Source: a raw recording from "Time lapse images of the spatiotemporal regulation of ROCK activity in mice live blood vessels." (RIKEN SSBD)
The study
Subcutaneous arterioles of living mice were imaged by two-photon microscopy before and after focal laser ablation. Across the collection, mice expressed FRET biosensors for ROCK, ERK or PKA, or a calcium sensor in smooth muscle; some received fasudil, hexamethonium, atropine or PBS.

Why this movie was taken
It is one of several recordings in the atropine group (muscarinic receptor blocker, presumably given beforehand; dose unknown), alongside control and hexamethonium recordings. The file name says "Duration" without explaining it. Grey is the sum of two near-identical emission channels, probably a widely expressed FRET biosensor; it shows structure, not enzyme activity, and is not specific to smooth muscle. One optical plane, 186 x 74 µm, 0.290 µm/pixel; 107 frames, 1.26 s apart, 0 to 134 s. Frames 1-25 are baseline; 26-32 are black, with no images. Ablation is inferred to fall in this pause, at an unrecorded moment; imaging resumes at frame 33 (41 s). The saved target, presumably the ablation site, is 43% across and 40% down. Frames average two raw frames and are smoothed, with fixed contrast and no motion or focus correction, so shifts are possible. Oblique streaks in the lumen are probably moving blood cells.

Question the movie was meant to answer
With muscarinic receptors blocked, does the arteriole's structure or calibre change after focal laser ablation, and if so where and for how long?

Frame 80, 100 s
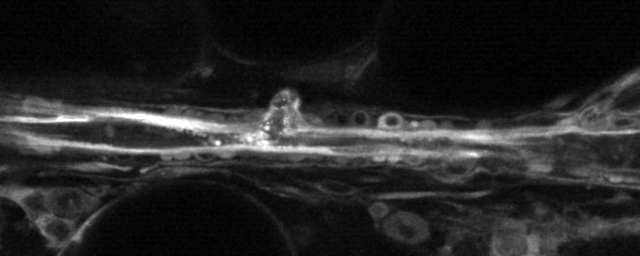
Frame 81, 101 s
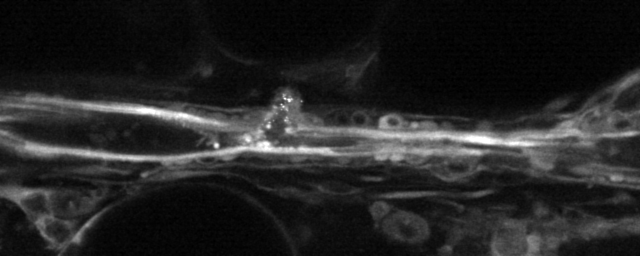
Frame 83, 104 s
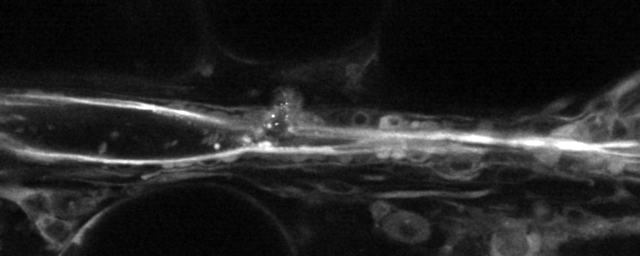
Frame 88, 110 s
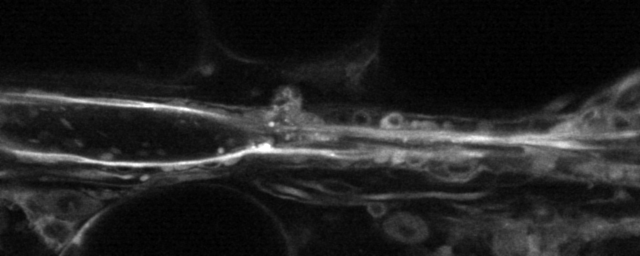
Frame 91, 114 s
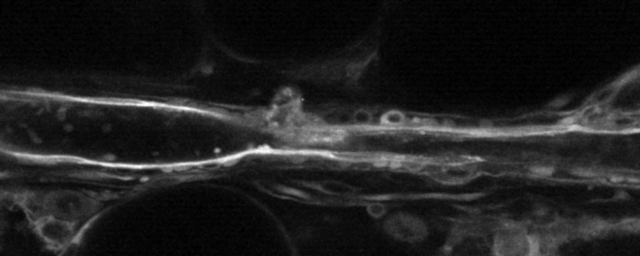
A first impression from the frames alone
Closed segments reopen by snapping, as if at a threshold. Seen: the short flank goes from about 6-8 to 11-12 µm in one frame interval after a slow opening. The distal stretch stays pressed shut for several seconds and then opens in one or two frames, while nearby perivascular structures mostly stay put. Known: smooth muscle relaxation is normally slower, and small vessels can show a critical opening pressure. Inference: muscle force may decline smoothly while adhesion or folding of the lining holds the lumen shut until pressure peels it apart. If so, visible 'duration of constriction' would not equal duration of muscle activation.

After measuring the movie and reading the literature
Clamped arteriole can spring open within seconds
After a laser injury, stretches of a tightly constricted small artery in a living mouse can reopen within one to three seconds rather than easing open, most likely because blood pressure returns to the collapsed vessel, although pressure and muscle activity were not measured.

A focal laser injury makes this skin arteriole clamp shut on both sides of the wound. The first reader reported that closed stretches reopen by snapping. That is seen in 2 of 3 reopening events here. Left of the wound the lumen drifts from about 5 to 7 um over several seconds, then reaches about 14 um within two frames, 80 to 82. The wall steps in the same frame along about 60 um, while background tissue shifts at most 0.4 pixel.

The distal event was described incompletely. That stretch had already reopened by about frame 50. It closed again over about frames 80-83, with narrowing beginning earlier, and reopened at frames 87-89. Closing ran from the wound outward; reopening ran back from the far end, about 50 um in roughly 2 s.

Each frame averages two raw frames and is smoothed. That would blur a step, not create one, and the intermediate width at frame 81 may be such a blend. A single plane could exaggerate the step if the vessel moved in depth.

What holds the vessel shut is untested: no pressure, flow or muscle signal exists here. Sticking of the lining is disfavoured on the left, where the lumen was already a slit with one cell sitting in it and the outer tissue jumped too. It remains possible distally: the vessel was fully pressed shut, reopened as a wedge, and at frames 41-42 its fused line vanished abruptly while the outer wall widened slowly.

My best reading, at about 60%, is classical critical closing and opening: tone decays, and the vessel inflates when pressure returns or passes a threshold. Cells appear in the lumen at or just after the step in the 3 movies viewed closely, but muscle relaxation would also draw cells in. A fast change in muscle activity is about 20%.

Of five other movies, 2 step within one or two frames, 2 are intermediate, including one control, and 1 opens gradually. Snapping is therefore common but not universal, and atropine is not shown to matter. Opening of one flank with collapse of the other was seen once.

The nearest paper opened is a review stating that muscle tension can 'snap the vessel shut' until pressure exceeds a threshold. What is left as new is direct imaging of the step after laser injury. I could not find the source paper. The useful caution survives as inference: visible duration of closure need not equal duration of muscle activation. The decisive test is muscle calcium and upstream cell velocity at higher speed while pressure is stepped.

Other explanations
1. Fast change of muscle activity, conducted along the wall. Explains simultaneity along the flank and, as active constriction, the distal closing that began before the left opening. Less favoured because 6.7-8.4 um in about 2.5 s follows a slow drift. No activity signal, so not excluded. About 20%.
2. Adhesion or folding of the lining holds the lumen shut (first reader). Left flank: disfavoured, as the lumen was already a slit and the outer wall jumped too. Distal stretch: still possible, since it was fully apposed, reopened as a travelling wedge, and at 41->42 unsealed abruptly without an outer step. Whether muscle had already relaxed while it stayed shut cannot be judged from diameter, which is fixed once the lumen is gone. About 15%.
3. Movement of the vessel itself through the optical plane. Stage or focus jump is excluded by background, but a tangentially cut wall at the left edge disappears over 76-81, so some out-of-plane movement is likely and may enlarge the left step. As sole cause about 3%. The same tests do detect a true whole-field jump in Atropine 2a at 45->46.
4. Release of debris at the wound: it rearranges at frame 81 and could contribute. About 2%.

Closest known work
PMC12941644 (passages opened) is nearest: a review of arteriolar critical closing pressure, saying muscle tension can 'snap the vessel shut', that flow stays minimal until pressure exceeds a threshold, and that beds reopen one by one; it cites Burton 1951 and Nichol et al. 1951, which I did not read. Same: threshold closing and opening. What is left as new: direct images of the wall stepping open after focal laser injury, and the order of closing and reopening along one stretch.
PMC3908953 (passages opened): small-artery model; passages found concern network and structural stability, not snap opening.
PMC9481242 (searched words opened): optogenetic arteriole constriction in mouse brain; only a reference-list hit.
PMC7383902 (passages opened): biosensor intravital review; no arteriole vasospasm passage found.
PMC4188025 (listing only): smooth muscle calcium in ear arterioles; not opened.

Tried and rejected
Stage or focus jump: rejected. Automatic lumen width in fully constricted columns, and in all other movies, failed by jumping to perivascular gaps; discarded, and tissue displacement used instead. Lumen-content correlation as a flow measure: left drops from 0.83-0.99 to -0.36 at frame 81, but includes wall texture, and the flowing baseline is itself 0.90, so it fails as a test of stasis. 'The distal stretch stays shut' as residue of the original spasm: rejected. Atropine as a requirement for fast opening: not supported, since 1 control also opens over 2-3 frames. Collapse triggered by the left snap: weakened, because narrowing began earlier.

